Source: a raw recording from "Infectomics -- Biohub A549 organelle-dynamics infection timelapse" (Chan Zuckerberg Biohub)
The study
The archive collects 3D timelapses of live A549 human lung adenocarcinoma cells carrying fluorescent organelle reporters, left uninfected or infected with Zika or dengue virus, filmed on the Mantis label-free and light-sheet microscope. With this marker set there are nine fields of uninfected control (well B1) and nine of dengue virus at MOI 5 (well B2).

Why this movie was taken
It is one dengue (MOI 5) field of this collection, not chosen for any particular event. Top panel: light-sheet fluorescence, green = H2B (nucleus), magenta = CAAX (plasma membrane). Bottom panel: label-free phase of the same field, one plane. There are 44 frames, 28.1 min apart, from 4 h to 24.13 h after infection, taking the archive's 'hours post perturbation' as the first frame; 0.182 µm per pixel. No channel shown reports which cells are infected. Fluorescence is a projection that may not span the cells' whole depth, shown at gamma 0.7 and fixed contrast; the brightest parts can saturate. Bleaching, drift and focus are uncorrected. Fields of one well may overlap, so they are not independent replicates.

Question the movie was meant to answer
How do the nuclei, plasma membrane and overall form of cells in a dengue-exposed well behave over this period, and does this differ from uninfected controls?

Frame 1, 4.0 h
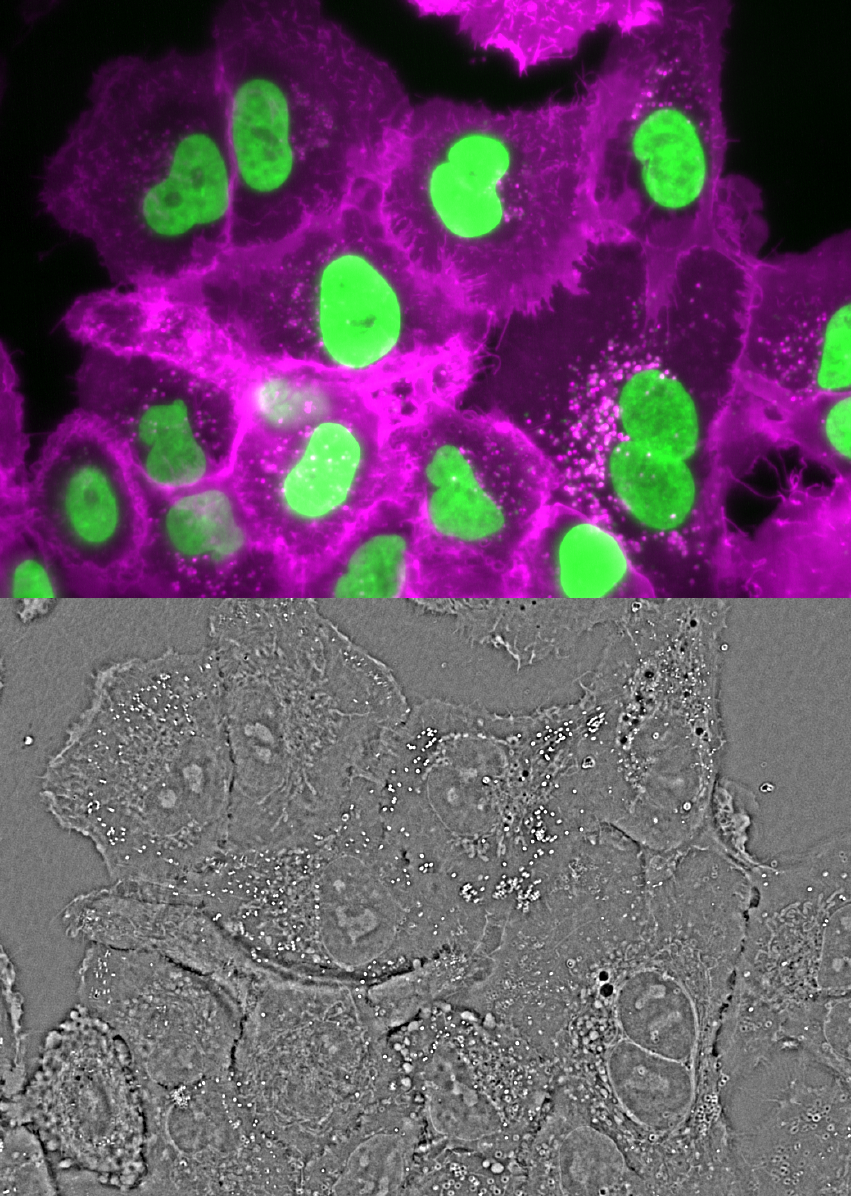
These A549 cells, from a human lung adenocarcinoma, grow as a loose epithelial patch with free edges where they can still spread and crawl. H2B is built into nucleosomes, so it reports chromatin; CAAX is a lipid-anchor tag that holds its fluorophore on the inner face of the plasma membrane and on some internal vesicles. Dengue is known to enter by endocytosis, fuse in acidic endosomes and replicate on remodelled ER, so at 4 h infected cells would probably be in early translation and replication. Neither marker shows who is infected; the movie can only test for downstream effects on division, adhesion, membrane traffic and survival.

For now the cells look mostly healthy and in interphase: they are flat, chromatin is uncondensed, nucleoli stand out in phase, and no mitotic figure is evident. Membrane brightens where neighbours overlap or fold, and fine protrusions fringe several borders. H2B level varies, probably through reporter expression. Several nuclei are lobed, and one large cell appears binucleate, with CAAX-positive vesicles, probably endosomes or lysosomes, clustered beside its nuclei. A smaller cell at the patch's edge has a beaded, blebby-looking margin, possibly stress. Such variation is common in A549 and cannot be assigned to virus without the control wells.

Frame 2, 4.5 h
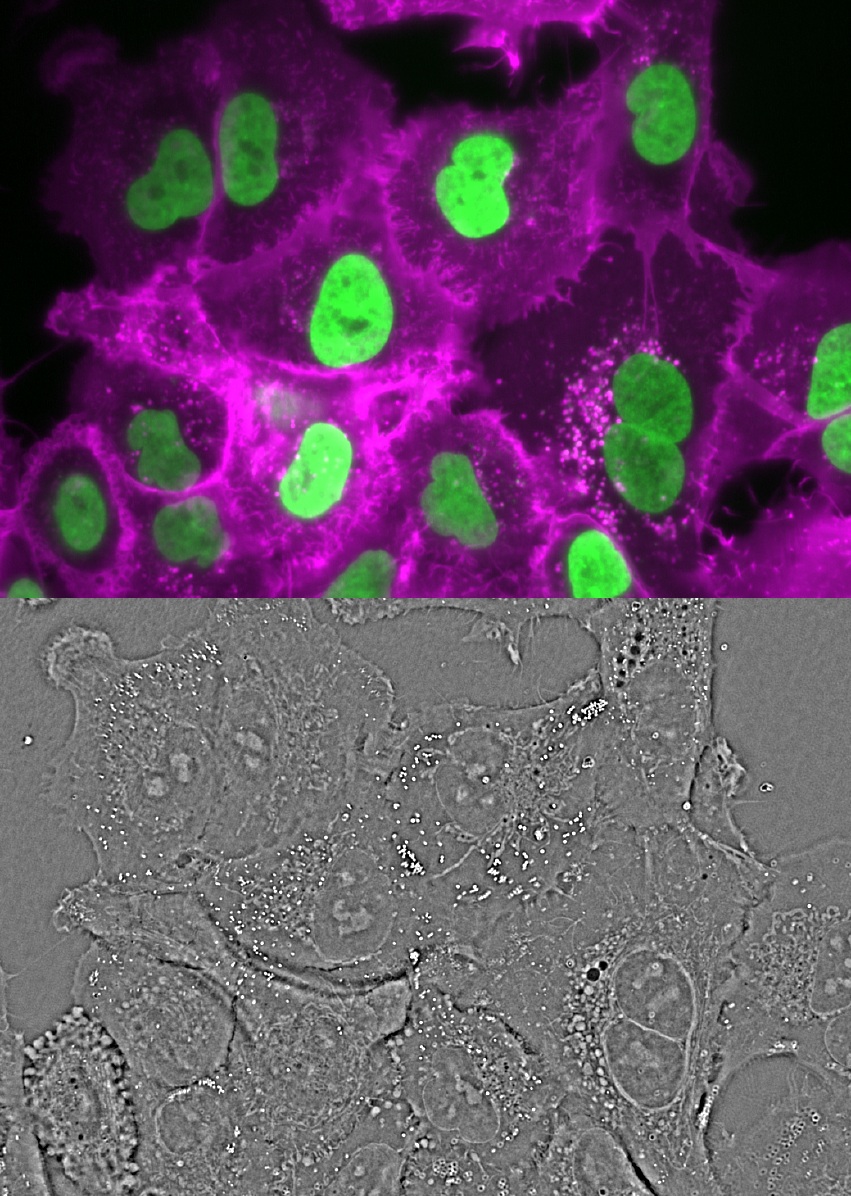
The patch is rearranging by crawling, and the clearest mover is the cell at the upper right. Its nucleus shifts several micrometres away from the binucleate cell, more than its neighbours' nuclei do. The broad membrane sheet it had laid across that cell narrows to a tapered tail with a few thin CAAX-positive strands. This looks like rear retraction: actomyosin probably pulls the trailing edge in while remaining adhesions hold out membrane tethers, or retraction fibres. A protrusion simply being withdrawn could look similar, but the nuclear movement favours migration.

At the patch's opposite free edge, the upper-left cell pushes out a rounded, ruffled lobe, as expected of actin-driven protrusion. The binucleate cell keeps its paired nuclei and perinuclear vesicle cluster, and the small edge cell is still beaded without collapsing.

Chromatin stays uncondensed, with no mitosis or death evident. H2B dims in many nuclei together, more likely bleaching or focus than chromatin loss. Nothing here needs infection to explain it.

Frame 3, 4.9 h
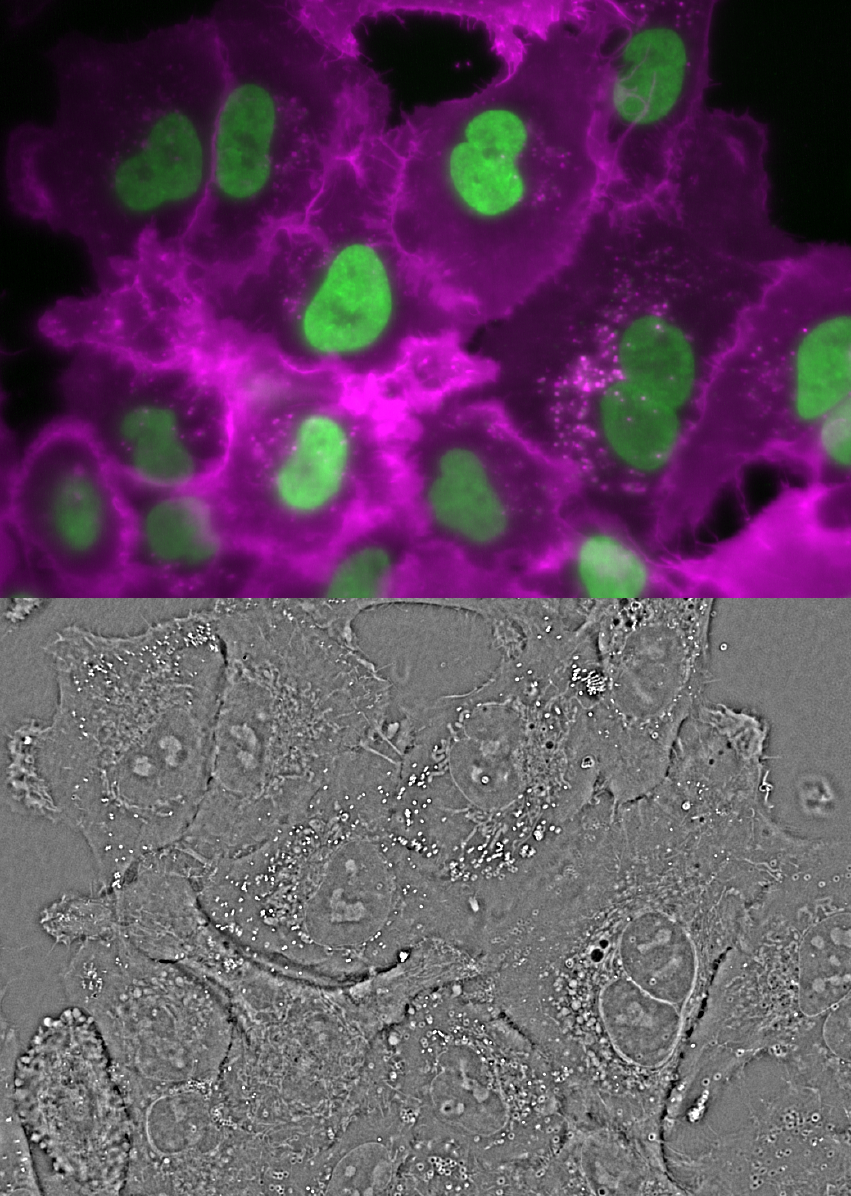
The large binucleate cell is now migrating too. It spreads a broad, thin lamella into the free space beside the upper-right cell, with a ruffled front in phase, and its paired nuclei follow in that direction by more than most neighbours' nuclei move. Branched actin probably pushes the front while actomyosin and microtubule motors bring the nuclei along. Some CAAX-positive vesicles now lie on the side facing the lamella, so the perinuclear cluster has stretched, perhaps by transport along microtubules or simply with the moving cytoplasm.

The upper-right cell moves further away, and its tail and tethers over this cell have withdrawn, strengthening the rear-retraction reading. On the binucleate cell's opposite flank, the right-hand neighbour advances over its margin. The gap at the top narrows as bordering cells spread.

The upper-left cell loses its ruffled lobe and forms another further along its free edge, so protrusion there is still exploratory. The small edge cell remains beaded. Nuclei stay in interphase; some blur is probably focus. This is ordinary motility, with no sign specific to virus.

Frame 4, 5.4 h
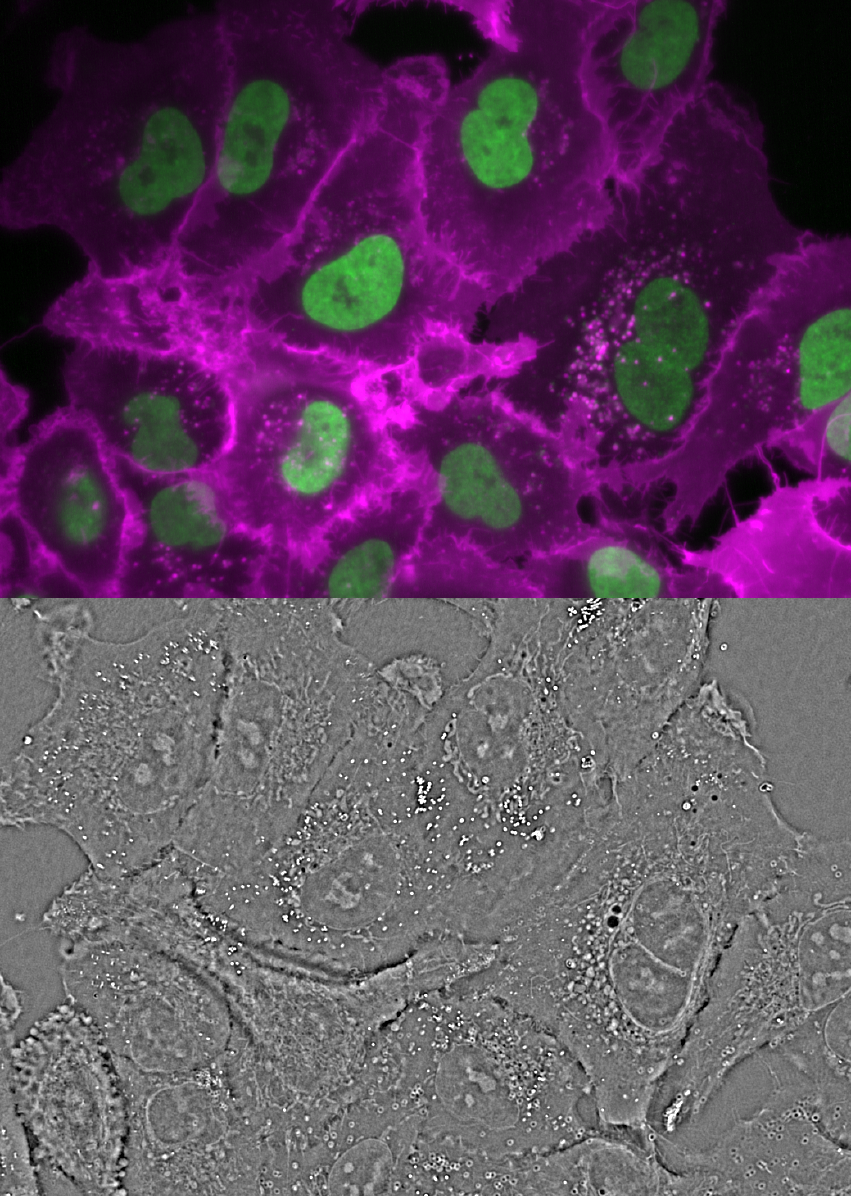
The binucleate cell is now moving as a polarised whole. Its nuclei advance about 7 µm toward the lamella, the vesicle cluster follows and extends ahead of them, and the trailing end narrows. Gaps lined with thin CAAX-positive strands widen behind it, as expected when actomyosin contraction pulls a rear off its adhesions, although the cells bordering those gaps may also be retracting. The upper-right cell and the one to its left shift about 6–7 µm the same way while the upper-left nuclei move less than 2 µm, so this is not just stage drift. Contact coupling may help them move together.

The central cell appears to push a tongue between its upper neighbours toward the top gap, with a new ruffle in phase where it meets the space. Its borders straighten and its nucleus, which has been rotating steadily since the first frame, turns by nearly 30°, probably under cytoskeletal tension. The upper-left cell's exploratory ruffles give way to a broad lamella.

No mitosis or death appears. Crisper vesicles in several cells are more likely focus than altered trafficking.

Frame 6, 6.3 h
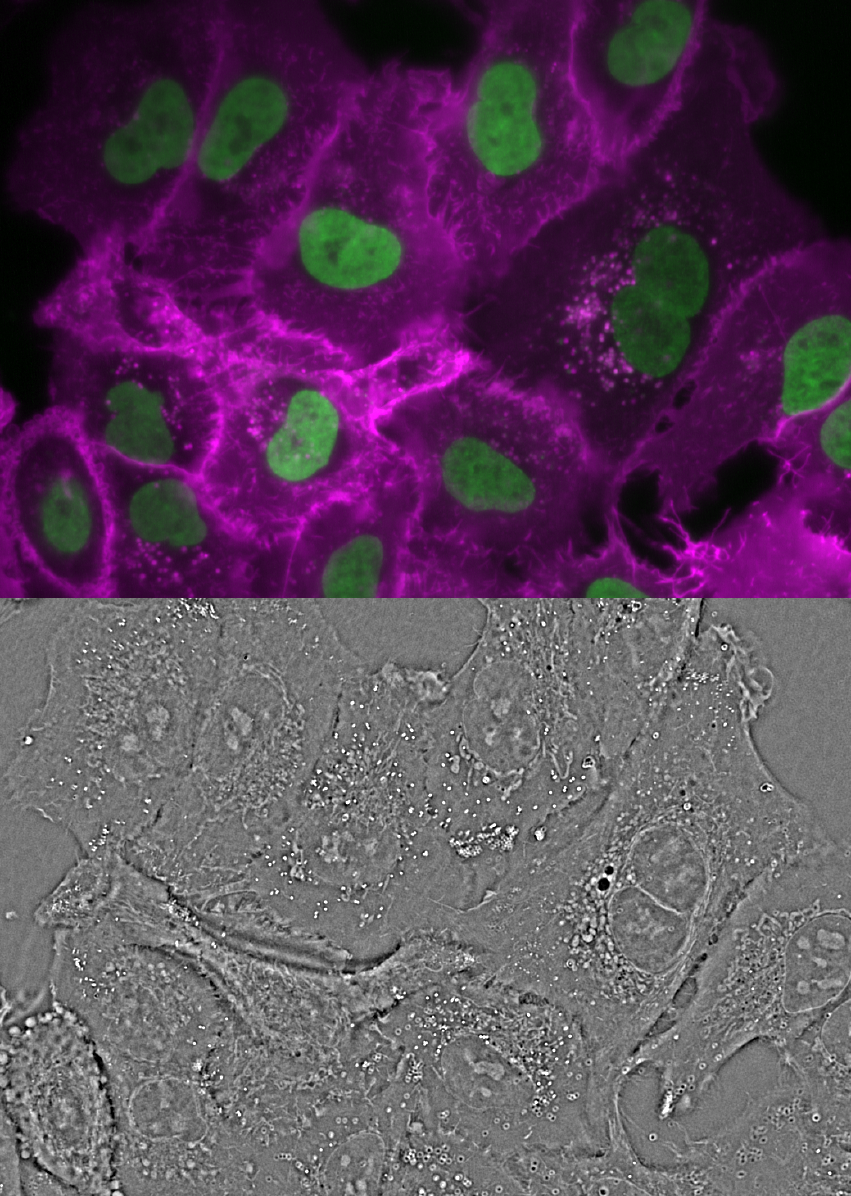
The central cell now joins the binucleate cell in migrating. Its nucleus travels about 7 µm toward the top gap while turning by roughly another 50°, and the granules seen in phase shift from around the nucleus to the side facing the front. The nucleus had begun to turn while it was still in place, but rotation and travel now run together, so the same cytoskeletal forces, probably microtubule motors and actin flow, may be turning it and hauling it forward. The tongue has widened into a fringed, ruffled front, and fine streaks at the opposite flank are probably retraction fibres.

The binucleate cell keeps moving, about 10 µm in 56 min, slightly slower than over the previous step. Its vesicles now sit in a tighter group beside the nuclei, so their earlier spread ahead of them was transient. Its rear has thinned to a strand, and the lower-right cell also withdraws, trailing branched tethers; both open the gap between them.

Below the central cell, a long, thick spindle cell lying across its neighbours pulls in its ragged membrane arm by several micrometres, and the loops along it consolidate. The beaded edge cell persists. No mitosis or death appears, and nothing here points specifically to dengue.

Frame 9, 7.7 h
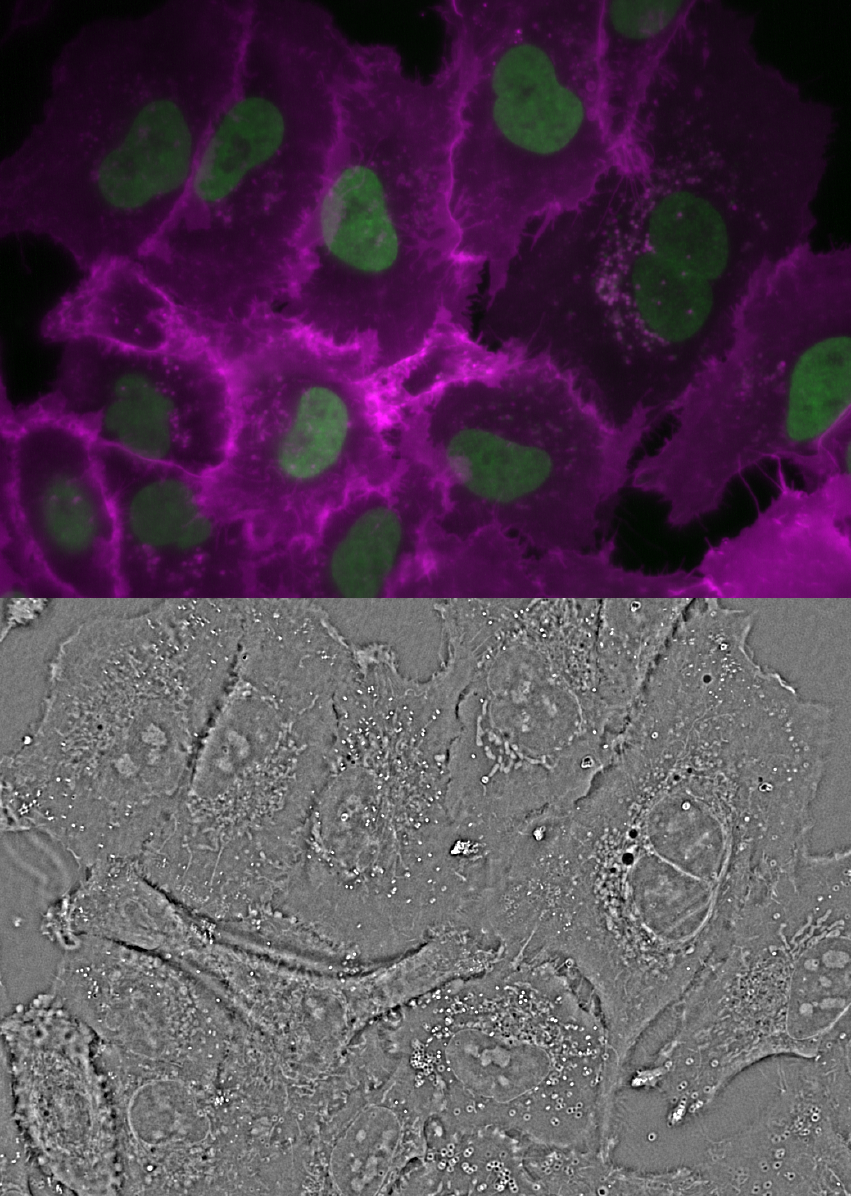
The binucleate cell now puts more into spreading its front than carrying its body forward. Its large ruffle in phase is replaced by a broad, flat lamella over new substrate, while its paired nuclei move only about 8 µm in 84 min, roughly half their earlier speed. Ruffle collapse followed by smooth spreading suggests that the new edge has gained adhesions. The upper-right cell keeps moving away, its nucleus partly leaving the field.

The central cell's nucleus turns by a further 60° or so as it moves about 5 µm forward, completing nearly half a turn since 4.0 h and lining up with the direction of travel. Sustained one-way rotation of this kind probably reflects lopsided pulling or actin flow along the nuclear surface while the cell settles its axis. Behind it, a serrated cleft opens against the binucleate cell, and its border with the upper neighbour tightens into a bright line. The cells are probably peeling apart where overlap or adhesion is weak as traction pulls on the sheet, leaving fine retraction fibres.

The beaded edge cell survives. Broad H2B dimming fits bleaching or focus; chromatin stays in interphase, with no evident death or virus-specific change.

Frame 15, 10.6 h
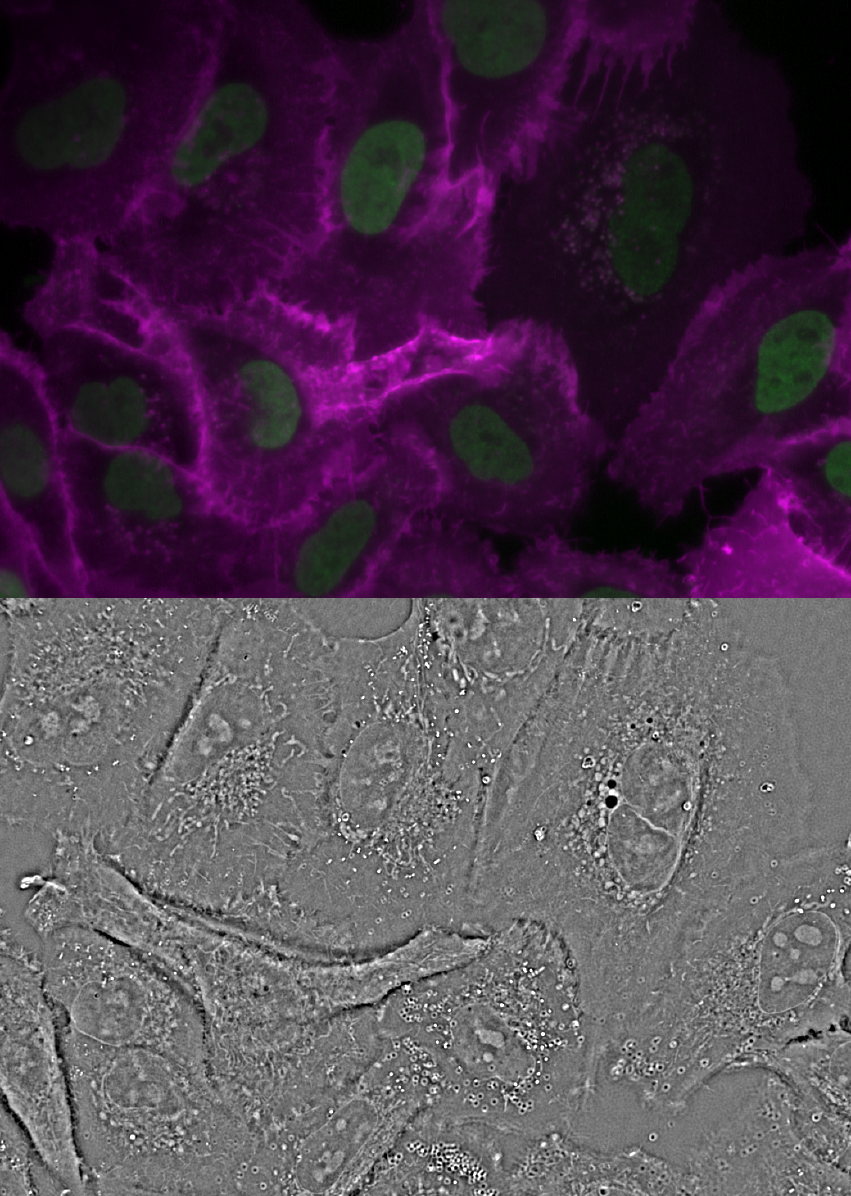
The small beaded edge cell recovers. Its blebby margin smooths early in this interval and the cell draws out into a slim spindle, so the beading was reversible surface remodelling, probably cortical blebbing before respreading, and not early death.

The long spindle cell with thick membrane arms stays stretched across its neighbours. In the flat cell that it partly covers, the nucleus changes from an oval to a bean, the dent deepening from about 9 h as its projected area shrinks by roughly a fifth. The overlying spindle, a centrosomal microtubule array or crowded organelles could press there. Flaviviruses are known to gather ER into perinuclear replication compartments (PMC10754076), which might do the same, but without an ER or viral marker this one case proves nothing.

Most nuclei shift together, from sheet movement or drift. Relative to them, the upper-left cell's nucleus travels outward behind its lamella, while the central cell's moves toward the binucleate cell and that flank becomes folded and streaked. The binucleate cell's front settles into a smooth arc; above it, the bordering cell retracts, leaving a comb of fibres. Neither mitosis nor death appears.

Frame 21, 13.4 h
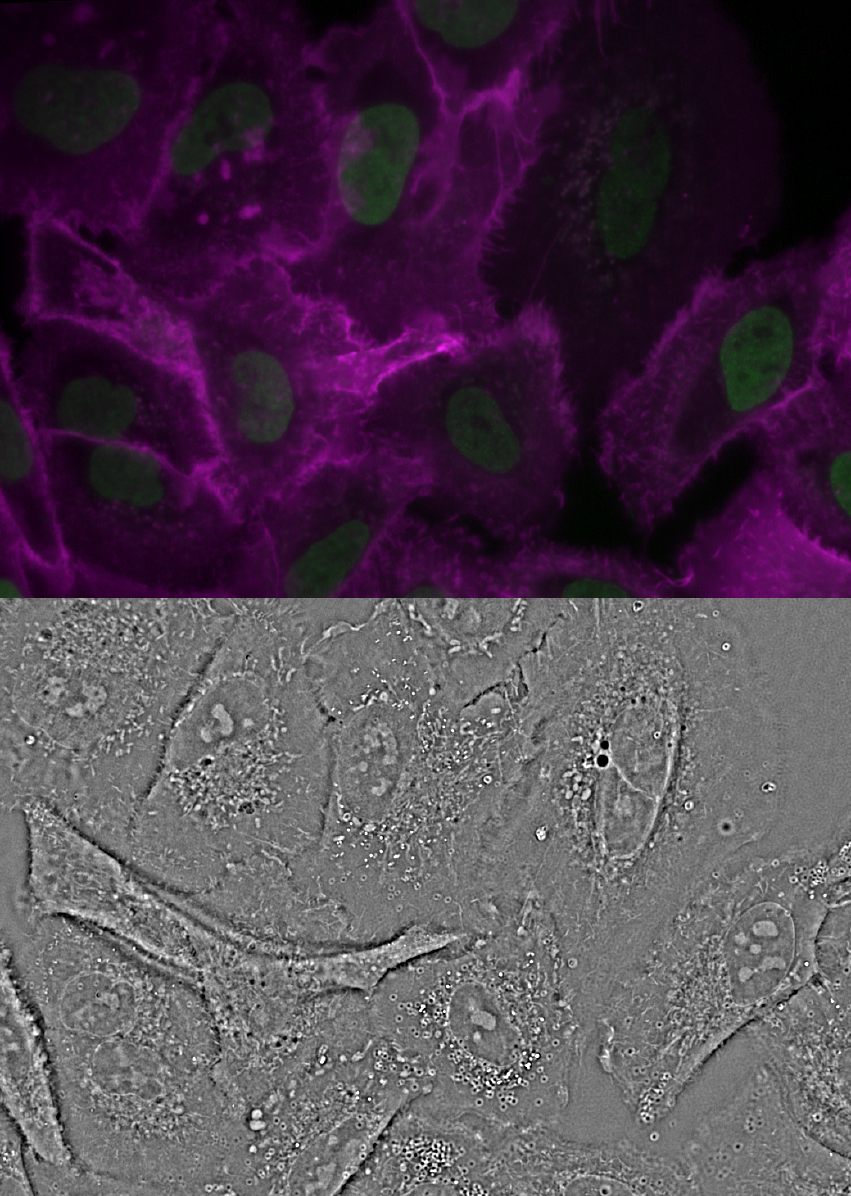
Two neighbouring upper cells accumulate CAAX-positive membrane beside their nuclei. From about 12.0 h, the cell left of the central one gains several large bodies within its granule-rich region, and the central cell a diffuse patch over one side of its nucleus; both persist. They are probably enlarged endosomes, macropinosomes or lysosomes, although folds of overlying membrane could look similar. Dengue can alter endomembranes, but neither marker can link these to infection.

The bean-shaped nucleus rounds back to an oval after its deepest dent at about 12 h. The dent was therefore reversible, which favours passing pressure from the cytoskeleton, organelles or the spindle cell lying over it, and weakens the idea of a stable viral compartment. The spindle's own dim nucleus now shows about 20 µm further out along its body.

Allowing for the common shift, the right-hand neighbour's nucleus moves about 6 µm toward the binucleate cell. Its rear peels off the cell below, opening a cleft and leaving a pointed tail. The central cell's folded flank flattens into a fringed sheet spreading toward the upper border, where the comb of fibres disappears. There is still no mitosis or death.

